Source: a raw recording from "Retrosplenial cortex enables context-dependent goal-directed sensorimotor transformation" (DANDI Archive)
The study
Thirsty head-fixed mice learn to lick for water within 1 s of a 3 ms single-whisker deflection, but only while one of two background noises plays (alternating every 20 trials); licking after a 10 ms tone is always rewarded. The authors ask how context changes the flow of cortical activity from sensation to movement.

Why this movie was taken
It is one of many sessions, not chosen for its content, and may be uneventful. Awake mouse RD039; left dorsal cortex through the cleared skull. GCaMP6f in layer 2/3 excitatory neurons (line inferred): brighter means more population calcium; single cells are not resolved. One dF/F panel, each pixel's 25th percentile subtracted, -2.3% black to +3.9% white. Anterior right, lateral up, midline along the bottom; top right is outside the brain. Clip 0-29.85 s, 200 frames, 0.15 s each (15 raw frames averaged), so faster timing is lost. Smoothed; no haemodynamic, motion or bleaching correction, so blood volume also alters brightness. Pixels 27.8 µm; picture enlarged 2x. Brown noise (whisker unrewarded): deflections at 2.9, 13.4, 23.0 s; first licks about 3.2, 13.6, 23.3 s, no water. Other movements are not listed.

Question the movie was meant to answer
Does cortical fluorescence change around whisker deflections and licks in the unrewarded context, and if so where and when?

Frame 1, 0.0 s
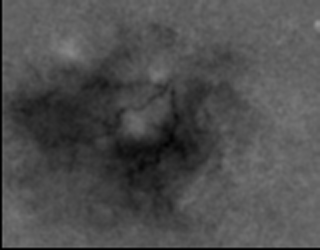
The excitatory neurons of layer 2/3 across the left dorsal cortex carry GCaMP6f, so each area's brightness reports pooled calcium from many cells and their processes, relative to that area's own low baseline. In mice, a whisker deflection normally travels through brainstem and thalamus to the contralateral barrel cortex, then to secondary somatosensory and whisker motor cortex. Licking engages frontal tongue and jaw motor areas, and movement often recruits much of the dorsal cortex. This mouse hears brown noise, which signals that whisker deflections earn no water, yet it will lick after all three. The clip probes how far sensory and licking-related activity spreads when no reward follows. At 0.15 s per frame, the order of the fastest steps will be blurred.

Now, 2.9 s before the first deflection, the cortex shows no widespread activation. Frontal cortex sits near baseline, while a broad central and posterior territory lies below it. Within or beside that territory, three small patches are relatively brighter, probably local spontaneous activity in somatosensory or neighbouring areas, though I cannot assign them without a map. The dark branching lines are surface vessels; their visibility suggests that blood volume, which absorbs light, contributes to the central dimming, alongside any real quiet in the neurons.

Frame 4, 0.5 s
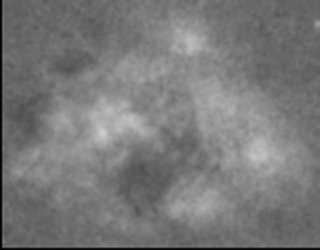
Layer 2/3 across the dorsal cortex moves from a quiet to a more active state within half a second, well over 2 s before the first deflection, so the whisker stimulus cannot be the cause. GCaMP6f first rises in the small central patch, probably somatosensory cortex, then spreads to adjoining tissue just posterior and lateral to it. By 0.5 s, separate foci are bright in far-lateral cortex, in frontal cortex and near the midline, probably including motor areas. A medial central region lags and stays relatively dim, and the posterior-lateral patch seen at the start has faded.

This patchy, multi-area rise suggests recurrent and long-range coupling among cortical areas. In awake mice, such events occur spontaneously or with whisking and other uninstructed movements; I cannot tell which here. The speed weakens my earlier emphasis on blood volume, which usually changes over about a second or more; the quickly fading vessel outlines could also reflect slight brain motion.

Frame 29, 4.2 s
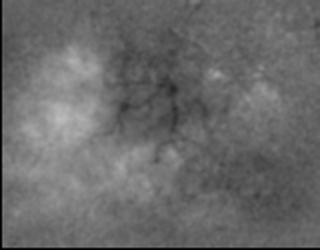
The spontaneous state spreads to most of the dorsal cortex by 1.1 s and wanes by 1.7 s. By 2.4 s, GCaMP6f is high mainly in central somatosensory cortex, so the whisker input arrives on ongoing activity. At 3.0 s, in the first frame after the deflection and before the lick, signal rises by about 1% at the expected single-whisker site of primary somatosensory cortex and nearly as much in secondary somatosensory cortex, while the tongue-jaw area, already falling, stays low. Another whisker task showed the same two early foci and an orofacial dip (PMC8285666), so this is probably a whisker response, although posterior and midline tissue rises too.

Medial central cortex, probably limb or trunk somatosensory cortex and slow to join earlier, climbs from the frame holding the lick to a strong focus at 3.6 s, with a weaker anterolateral focus. Tissue outside the brain flickers from about 3.2 to 3.8 s, so body movement around licking probably drives it.

By 4.2 s, the medial focus has largely collapsed, posterior cortex is still active, and the recently active central territory is below baseline. Its dark vessels fit delayed vasodilation absorbing light, so I discounted blood volume too strongly before.

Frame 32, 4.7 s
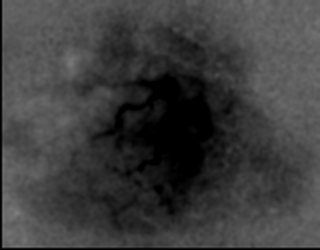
The cortex's blood supply is now probably responding to the earlier burst of activity, about a second after it peaked. Active neurons and astrocytes normally signal arterioles to dilate, and the added haemoglobin absorbs both excitation and GCaMP light. A branching surface vessel, probably an artery and already outlined at 4.2 s, darkens together with its branches and a neighbouring anterior vessel at 4.3 s; by 4.5 s the tissue between them is following, and by 4.7 s much of the tissue around and anterior to them is below the display floor. Vessels darken along their length without matching bright edges, and tissue outside the brain is steady, which favours added blood over brain movement. Work that recorded both signals found blood lagging GCaMP by 0.6-1.5 s (PMC5648115), much as here.

Meanwhile the posterior activity fades, mostly by 4.5 s, probably as calcium is cleared, with absorption adding to the loss. The dark centre therefore cannot be read as silenced neurons. Vascular signals can evidently change here within half a second, faster than I allowed at 0.5 s.

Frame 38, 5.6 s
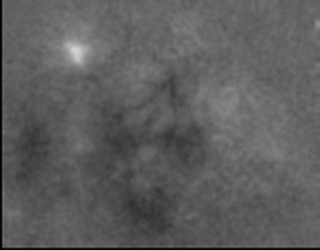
The central vascular response peaks and reverses, lifting much of the optical mask from the neurons. Absorption is deepest at 4.7-4.8 s, then the tissue recovers first, leaving the artery-like trunk and its branches sharply dark at 5.1-5.3 s; these have nearly faded by 5.6 s. That sequence fits vessels constricting back and haemoglobin leaving. A return this complete in under a second is quick for blood alone, so renewed calcium may contribute.

Posterior cortex, active until about 4.2 s, is below baseline from 4.7 s, darkest near 5.3 s and then partly recovers. A similar lag of about a second suggests a local vascular response there too, later than the central one, though falling calcium could look the same.

Meanwhile a small posterior-lateral population, at about the expected position of auditory cortex, fires in two bouts: a broader one near 5.0 s, then a compact one at 5.4-5.6 s. That on-off timing is neuronal rather than vascular. No listed stimulus coincides, so it is probably spontaneous, movement-related or a response to fluctuations in the noise.

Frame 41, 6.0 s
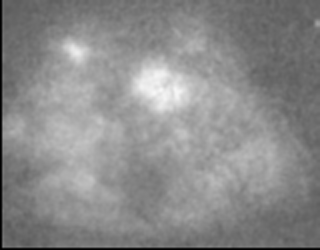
Layer 2/3 enters a second widespread active state, led by one compact population in lateral central cortex. It lies roughly 0.6 mm anterior to the site that rose after the deflection at 3.0 s, between the single-whisker and tongue-jaw areas, so it probably belongs to face somatosensory cortex serving the snout or more anterior whiskers. GCaMP6f begins rising there at 5.7 s around the fork of the artery-like vessel, with a weaker rise in frontal cortex. By 6.0 s the central focus is intense, and posterior and medial cortex have joined, mostly in the last 0.15 s. The medial central region is again relatively dim, as at 0.5 s, so it may tend to join these states late.

The next deflection is over 7 s away, so this is not stimulus-evoked. A self-initiated face movement could explain it, with sensory feedback driving the focus and arousal recruiting the rest, but internally generated activity would look similar. So rapid, local a rise is mainly calcium rather than blood clearing, which strengthens the case that renewed firing helped the centre recover earlier.

The posterior-lateral population stays active throughout, peaking near 5.8 s, so its second bout was longer than I had described.

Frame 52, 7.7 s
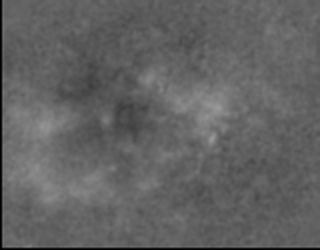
The widespread state passes from lateral central cortex to posterior cortex, probably visual areas, and then ends. The central population fires only briefly: by 6.3 s its GCaMP6f no longer stands out from the general rise, about as fast as the indicator can clear. By then posterior cortex is near its brightest and the posterior-lateral population is still active. Posterior signal outlasts the rest, suggesting longer firing, while activity elsewhere subsides by about 6.9 s. The medial central region stays relatively dim, so it is not simply a late joiner, as I proposed.

A weaker bout follows at 7.0 s, anterior and medial to the earlier central focus, at about the expected tongue-jaw somatosensory area. By 7.4 s its peak lies further medial in the same territory, and by 7.7 s it is fading. An unlisted face or mouth movement could explain it, but nothing here reports one.

Patches between the central and posterior areas are now below baseline, from reduced firing or added blood. The artery-like vessel does not darken strongly after this intense focus, so local activity alone may not explain the dimming at 4.7 s; movement or arousal may have contributed.

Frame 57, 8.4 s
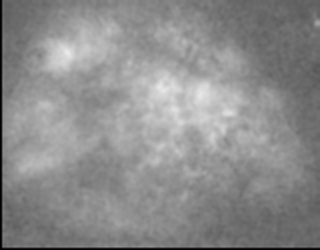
Layer 2/3 enters a third widespread active state, this time starting from the anterior patch near the probable sensory-motor border. That population had not finished firing, as I implied at 7.7 s: its GCaMP6f lingers at 7.8 s, then climbs sharply by 8.0 s while tissue between it and posterior cortex stays below baseline. Posterior cortex and the posterior-lateral population join from 8.1 s, the latter becoming intense by 8.2 s. Most of the dorsal cortex is then recruited within 0.15 s, and by 8.4 s a second central peak lies just posterior to the first. Tissue outside the brain does not brighten with it, which argues against an illumination change.

The previous state began in lateral central cortex, so these states have no fixed starting point. The next deflection is 5 s away. Sharp bright streaks along vessels at 8.1-8.2 s suggest brain motion, so a self-initiated movement is plausible, though unconfirmed. The formerly dim tissue brightens last and least, so lingering blood may still partly mask it.

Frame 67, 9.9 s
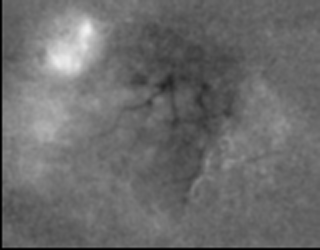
The third active state becomes the strongest so far, then appears to start the same vascular response as before. By 8.7 s, the two central populations have merged into one intense focus, probably in face somatosensory cortex. At 8.9 s GCaMP6f is high across nearly the whole dorsal cortex, including medial tissue that earlier stayed dim. Posterior cortex is strongest near 9.2 s; the centre fades first, by 9.6 s, and most other areas follow by 9.9 s. Tissue outside the brain flickers from about 8.6 to 9.2 s, so a body movement probably accompanies this state and may explain its breadth.

The artery-like tree then stands out dark at 9.9 s, about a second after the central peak, with the tissue around it only slightly below baseline, as at 4.2-4.3 s, when absorption was still growing. No lick is listed here, so this dimming does not need a scored lick, though movement may contribute; the weaker darkening after 6.0 s may reflect that bout's brevity. Paired bright and dark edges along a more medial vessel indicate some brain motion too.

The posterior-lateral population, meanwhile, rises again from 9.6 s and becomes intense in two adjoining lobes, so its firing is partly independent of the wider state.

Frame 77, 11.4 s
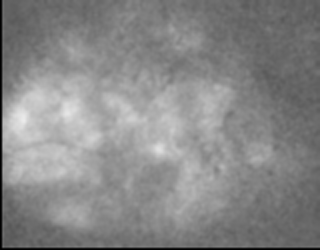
The blood response now appears to follow the third active state across the cortex, before a fourth state begins. Central absorption deepens to about 10.2 s, roughly 1.3-1.5 s after the central calcium peak. Posterior cortex, which peaked later, falls below baseline only from about 10.5 s and is darkest at 10.7 s, while the centre is recovering. That matching order favours local neurovascular coupling over purely global motion or arousal, though falling calcium may add to the posterior dimming.

Between 10.7 and 10.9 s, central, frontal and lateral populations brighten together, probably too fast and patchily for blood clearance alone, so layer 2/3 is probably firing again. The posterior-lateral population resurges at 11.1 s. Posterior cortex stays dim until then, but by 11.4 s is among the most active areas. A medial central patch remains relatively dim. The next deflection is 2 s away, and tissue outside the brain is steady, so this state is again spontaneous or linked to a movement too small to register there.

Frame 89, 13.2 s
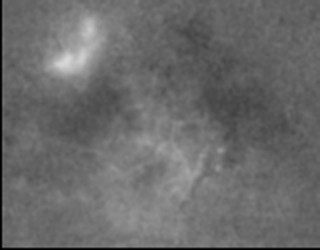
The fourth active state winds down through a last strong burst in face cortex, leaving layer 2/3 quieter before the second deflection at 13.4 s. GCaMP6f falls gradually to 12.3 s, with posterior cortex still active, and rebounds briefly there and around the centre at 12.4 s. Then a band running from lateral central cortex to the tongue-jaw area brightens at 12.6 s and becomes intense at 12.8 s, with weaker frontal activity. It probably represents face somatosensory cortex, so an unlisted face movement is possible. The band contracts to its posterior end by 12.9 s and has collapsed by 13.2 s.

Meanwhile the posterior-lateral population, weak at 12.3 s, fires from 12.6 s and is intense by 13.2 s, while its neighbours fall below baseline. Such local opposition again shows partial independence, and it cannot be a response to a deflection still to come.

Lateral, frontal and posterior tissue is now dim, perhaps from calcium clearance plus blood recruited by the fourth state. A more medial vessel has paired bright and dark edges, indicating brain displacement. A new central response should stand out against this background, though not free of blood and motion effects.

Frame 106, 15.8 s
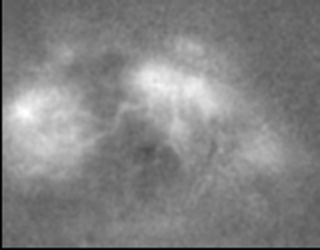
Layer 2/3 gives a second lick-related response in medial central cortex, probably limb or trunk somatosensory cortex. GCaMP6f there, slightly raised while neighbouring tissue dimmed, more than doubles at 13.5 s, in the frame holding the listed lick, and stays high with posterior cortex at 13.7 s. Tissue outside the brain flickers from 13.5 to 13.8 s, and most spontaneous states leave this region relatively dim, so the response probably reflects movement around licking. The single-whisker site also rises by about 1% at 13.5 s, but within this broader change and without a separate focus, so a whisker response cannot be told from the lick.

Activity has largely collapsed by 14.1 s, and wide dimming follows. The formerly intense posterior-lateral population is now dark, as delayed local blood would predict. But posterior cortex is darkest at 14.4 s, before the centre at 14.7 s, and the central dip then lies mainly anterior and lateral to the medial focus. This weakens my 11.4 s preference for purely local coupling; movement-related blood or reduced firing may contribute.

Tissue recovers by 15.3 s and the artery-like tree turns bright. A fifth active state then engages lateral central and posterior cortex by 15.8 s, with weaker frontal activity and no listed stimulus, while medial central cortex stays dim.

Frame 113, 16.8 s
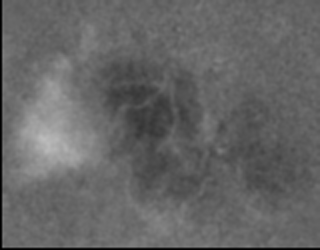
Layer 2/3's fifth active state peaks, spreads and then contracts to posterior cortex. Lateral central and posterior populations are strongest at 15.9 s. By 16.1 s GCaMP6f has risen weakly across medial and frontal cortex too, while the lateral central focus is already falling. Posterior cortex, probably visual, again fires longest: it is still active at 16.8 s, its peak now more medial, with the centre and frontal cortex below baseline. No listed stimulus or lick accompanies this sequence.

The central dimming follows the peak by about 0.9 s, as before, but the artery-like tree stays brighter than the tissue around it instead of darkening with or before it as at 4.3-4.7 s. Its bright branches from 15.8 s onward suggest a narrowed artery holding less blood than at baseline, though brain motion could contribute. The dark tissue may therefore reflect reduced firing more than earlier dips did, or blood in smaller vessels; my artery-first account does not explain every dip.

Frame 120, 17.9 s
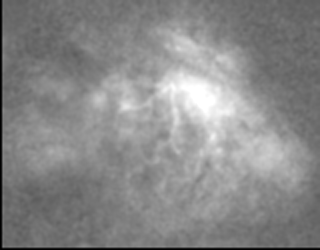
Layer 2/3 switches within about 0.5 s from a posterior-medial activity pattern to an anterolateral one, the sixth active state. As posterior cortex fades, GCaMP6f rises along the midline from 17.0 s, perhaps in retrosplenial and medial motor cortex. By 17.4 s several compact central foci join, then most weaken by 17.6 s. A band from lateral central to frontal cortex then lights up within 0.15 s and intensifies by 17.9 s, while the midline dims. Its strongest focus was faintly active at 17.4 s, so that population had a brief precursor.

The band probably spans face somatosensory and orofacial motor cortex, so an unlisted face or mouth movement could explain it; the next deflection is 5 s away.

The central dip lifts by 17.1 s while the artery-like tree stays bright. This supports my doubt that the artery drove this dip, and such persistence fits sustained narrowing better than a passing brain movement.

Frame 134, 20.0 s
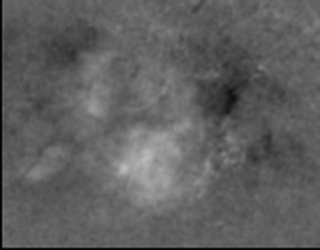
Layer 2/3's sixth active state peaks and ends, then lateral and medial central cortex fire in sequence with no listed stimulus or lick. From 18.1 to 18.5 s the anterolateral band, at the expected tongue-jaw somatosensory and frontal orofacial areas, is at its most intense, joined by the posterior-lateral population. The band weakens from 18.8 s, and activity lingers around the artery fork. At 19.3 s that lateral face focus surges, and medial central cortex, probably limb or trunk somatosensory cortex, peaks at 19.5-19.6 s and has partly cleared by 20.0 s.

The order, lateral focus then medial focus, repeats that of the first lick trial at 3.3-3.6 s, so the medial response at 13.7 s was not specific to the task. Tissue outside the brain flickers and vessel edges appear from 19.2 s, so body movement probably drives it, though an unlisted lick is possible.

Meanwhile the anterolateral, frontal and posterior-lateral sites active at 18.1 s fall below baseline within about 1.2-1.7 s. That spatial match again favours local neurovascular coupling, with possible reduced firing or motion effects. The artery-like tree's brightness fades, suggesting its narrowing is easing.

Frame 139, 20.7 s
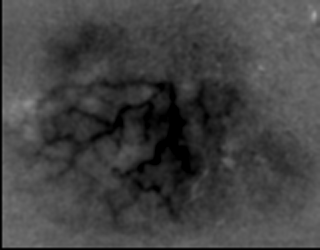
Medial central cortex, probably limb or trunk somatosensory cortex, fires again before its blood supply responds, so the partial clearing I noted at 20.0 s was only a pause. GCaMP6f climbs through 20.1 s and becomes intense along the focus's lateral border at 20.3 s, as posterior cortex joins within 0.15 s. By 20.4 s most of the focus is fading, while its posterior-lateral corner and posterior cortex stay strong. No stimulus or lick is listed, but tissue outside the brain flickers throughout, so a continuing body movement probably drives this.

The artery-like tree darkens faintly within the medial focus from 20.3-20.4 s, clearly by 20.6 s and below the display floor by 20.7 s, with few paired bright edges, which favours added blood. This is about a second after the surge at 19.5-19.6 s, so that surge may have triggered it. The lateral trunk darkens too, although tissue around it was by then weakly active; dilation probably spreads upstream along the vessel wall, as imaged in awake mouse pial arteries (PMC7481125). Motion in depth may add to the darkening while the animal moves.

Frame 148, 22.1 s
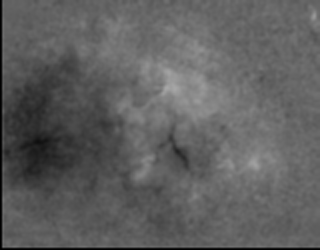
The blood response to the medial central firing spreads from surface artery to tissue, peaks and largely reverses, letting neuronal activity show again. The artery-like tree was dark first; by 21.0-21.1 s the tissue between its branches is also below the display floor, probably as smaller downstream vessels fill. This smooth deepening makes the motion in depth I suggested at 20.7 s less necessary.

Posterior cortex darkens only slightly behind the centre, except at its far edge, but reaches its minimum later, at 21.3 s, and is still about 1% below baseline at 22.1 s when the centre has recovered. Later posterior calcium could explain that longer dip through local neurovascular coupling, with falling calcium possibly contributing.

Absorption lifts around the lateral trunk between 21.3 and 21.6 s, but the medial fork clears only by about 22.1 s, thinning until one branch stays dark. Renewed firing probably helps: GCaMP6f rises in lateral patches by 21.6 s, then around the lateral trunk, probably in face somatosensory cortex, by 22.1 s. The deflection is still 0.9 s away, so it will again meet ongoing activity.

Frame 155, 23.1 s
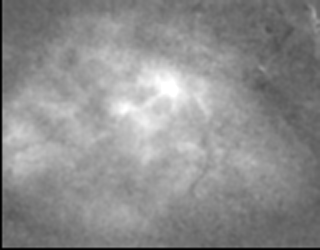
Layer 2/3 builds a seventh active state before the third deflection, then the whisker areas rise sharply. GCaMP6f climbs across lateral central and frontal cortex by 22.4 s, and the posterior-lateral population fires briefly at 22.4-22.5 s. Posterior cortex recovers slowly from its probable vascular dip until 22.5 s, then brightens clearly by 22.8 s, too quickly for blood clearance alone.

At 23.1 s, just after the deflection and before the listed lick, signal jumps by about 1.5% at the single-whisker site of primary somatosensory cortex and equally in secondary somatosensory cortex, the largest single-frame rise either site has shown. A focus at the artery fork, anterior to the whisker site, intensifies too, while the tongue-jaw area, strong at 22.9 s, stops rising. The same pair of whisker areas rose at 3.0 s, so a whisker response is likely. Both sites were active beforehand, however, medial central and posterior tissue brightens simultaneously, and tissue outside the brain begins to flicker in this frame, so early movement or ongoing activity may contribute.

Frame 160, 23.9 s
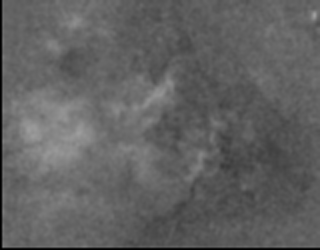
Medial central cortex, probably limb or trunk somatosensory cortex, takes over from lateral central cortex as the mouse licks. The population at the artery fork stays intense at 23.3 s but has weakened by 23.4 s, when the medial focus is at its most intense, about 0.1 s after the lick. The single-whisker site stays high through 23.3 s and fades over the next half second; that brief firing fits a whisker response better than a prolonged state, but earlier activity there still leaves it unproven. A medial focus has now accompanied all three licks, most simply as body movement around licking. Its rise began at 23.1 s, one frame before the listed lick, as tissue outside the brain started to flicker, so movement preparation or an early movement precedes the scored lick; its firing near 20 s shows that it needs no listed lick.

No distinct frontal tongue-motor focus appears. Frontal cortex reaches baseline by 23.7 s and drops below it by 23.9 s, probably from calcium clearance and blood recruited by the seventh state, since that is early for lick-driven blood. The medial focus has mostly cleared by 23.9 s, while posterior cortex again outlasts it. Bright artery branches suggest arterial narrowing or brain motion.

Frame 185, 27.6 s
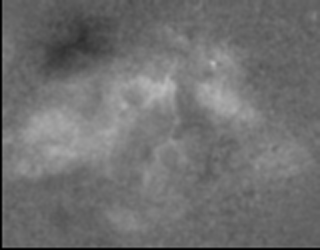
Layer 2/3 passes through another probable vascular dip, then enters an eighth active state. At 24.3-24.4 s, about 1.1 s after the lick, central and frontal cortex are strongly dark. Anterior-central dimming has now followed every listed lick by about 1.0-1.6 s, so movement or arousal may help recruit blood, although similar dips occurred without listed licks. Posterior cortex, active for longer, is darkest slightly later, at 24.6-24.9 s, as local coupling predicts.

By 25.1 s GCaMP6f is high in a compact central focus. The posterior-lateral population then peaks in two lobes at 25.5 s, and the tongue-jaw somatosensory area at 25.8 s with frontal orofacial cortex, so an unlisted mouth or face movement is possible. Posterior cortex is strong by 26.4 s and outlasts the centre. No stimulus is listed.

The posterior-lateral site is dark by 26.4 s, about 0.9 s after its peak, and stays dim with a partial recovery through 27.6 s, too long for brief motion; added blood or reduced firing could explain it. The tongue-jaw area, despite firing as strongly, only returns near baseline at 27.0 s, which weakens my case that local activity alone sets these dips. By 27.6 s lateral central foci flank the artery trunk as firing resumes.

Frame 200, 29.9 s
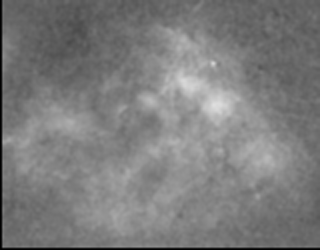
Layer 2/3 passes through two more active states, both led by lateral central cortex, probably face somatosensory cortex anterior to the single-whisker site, with no listed stimulus. The foci flanking the artery trunk at 27.6 s give way to one intense focus by 27.9 s, which is more diffuse at 28.4 s while posterior cortex stays active. By 28.8 s posterior cortex is well below baseline, and the posterior-lateral population, dark until 27.8 s, fires in two lobes, again partly independently.

Two central foci reappear at 29.1 s. Posterior cortex then brightens within about 0.3 s, too fast for blood clearance alone, so calcium is probably rising there. By 29.9 s the central peaks have shifted anteriorly, with frontal and medial cortex joining.

The centre shows no deep dip after its 27.9 s peak, although renewed firing could hide one. Local firing therefore predicts blood dips unreliably. Overall, medial central cortex rises around all three licks, probably with movement. The single-whisker site also rises in the first frame after every deflection, most cleanly at 3.0 s, but three trials on ongoing activity leave that response likely rather than proven.

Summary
Layer 2/3 excitatory neurons of the dorsal cortex alternated between quiet and roughly ten multi-area active states in 30 s, most with no listed stimulus. Lateral central cortex, probably face somatosensory cortex just anterior to the single-whisker site, often led (6.0, 12.8, 15.8, 27.9 s); other bouts centred on the tongue-jaw area (7.0, 17.9-18.5, 25.8 s). The strongest state (8.0-8.9 s) began near the sensory-motor border. Posterior cortex, probably visual, usually outlasted the rest. A small posterior-lateral population, probably auditory cortex, sometimes fired while its neighbours were dim (13.2 s). Medial central cortex, probably limb or trunk somatosensory cortex, fired around each listed lick (3.6, 13.7, 23.4 s), but also without one (19.5-20.3 s).

After many states, cortex darkened for about a second, sometimes along an artery-like tree (4.7, 10.2, 20.7 s). Active tissue normally recruits blood, whose haemoglobin absorbs light, so these dips probably mix vascular responses with falling calcium and some brain motion. Posterior dips usually reached their minimum after central ones, as their calcium peaks did, which fits local coupling, but at 14.4 s posterior cortex was first, and dips varied too much for local activity alone to explain them. In a calcium-insensitive tdTomato recording from the same study, brightness also swung by up to about 2% in the centre, in broad gradients and vessels rather than compact foci.

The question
Yes for licks, probably for the whisker. Cortical fluorescence changed around all three deflection-lick pairs. Medial central cortex brightened from the frame of the lick or one frame before it, peaking within about 0.1-0.4 s (3.6, 13.7, 23.4 s), and anterior-central cortex dimmed about 1.0-1.6 s after it (4.7, 14.7, 24.3 s). Flicker outside the brain accompanied each response, so body movement around licking is the simplest explanation.

The single-whisker site of primary somatosensory cortex rose by about 1.1-1.5% in the first frame after every deflection (3.0, 13.5, 23.1 s), among its six largest single-frame rises in the clip. At 3.0 and 23.1 s secondary somatosensory cortex rose with it, before the listed lick, as in another whisker task (PMC8285666). At 13.5 s the rise fell in the lick frame and had no separate focus. Activity was ongoing and movement began at 23.1 s, so a whisker response is likely but unproven. No distinct frontal tongue-motor focus appeared at the listed licks. Three trials without rewarded-context or no-lick comparisons cannot show a context effect.

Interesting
1. The posterior-lateral population fires partly independently, in one or two lobes (5.4, 9.8, 13.2, 25.5, 28.8 s). It lies within about 0.2 mm of the expected auditory cortex and may respond to fluctuations in the brown noise, or fire spontaneously. I am confident of the independence, fairly confident of the area and unsure of the cause. Tone mapping and aligning its firing to the noise waveform would test this.

2. The artery-like tree darkens before the surrounding tissue at 20.3-21.1 s, including a trunk beside weakly active cortex, yet stays bright from 15.4 to 19.5 s, even during the dip at 16.8 s. This could mean upstream-conducted dilation in one case and sustained narrowing in the other. I am moderately sure of dilation and less sure of narrowing. Haemoglobin-sensitive reflectance imaging and two-photon vessel diameters would test it.

3. Tissue outside the brain flickered in five main bouts (3.2-3.8, 8.6-9.2, 13.5-13.8, 19.2-21.1, 23.1-23.3 s), and medial central cortex brightened in all five, only two of them without a listed lick. It probably tracks body movement, although the bout at 8.6 s was cortex-wide and blood masks this region afterwards. At 3.3-3.6, 19.3-19.6 and 23.1-23.4 s a lateral face focus preceded it, so 19.3 s may be an unscored lick. Body and tongue video with haemodynamic correction would test it.

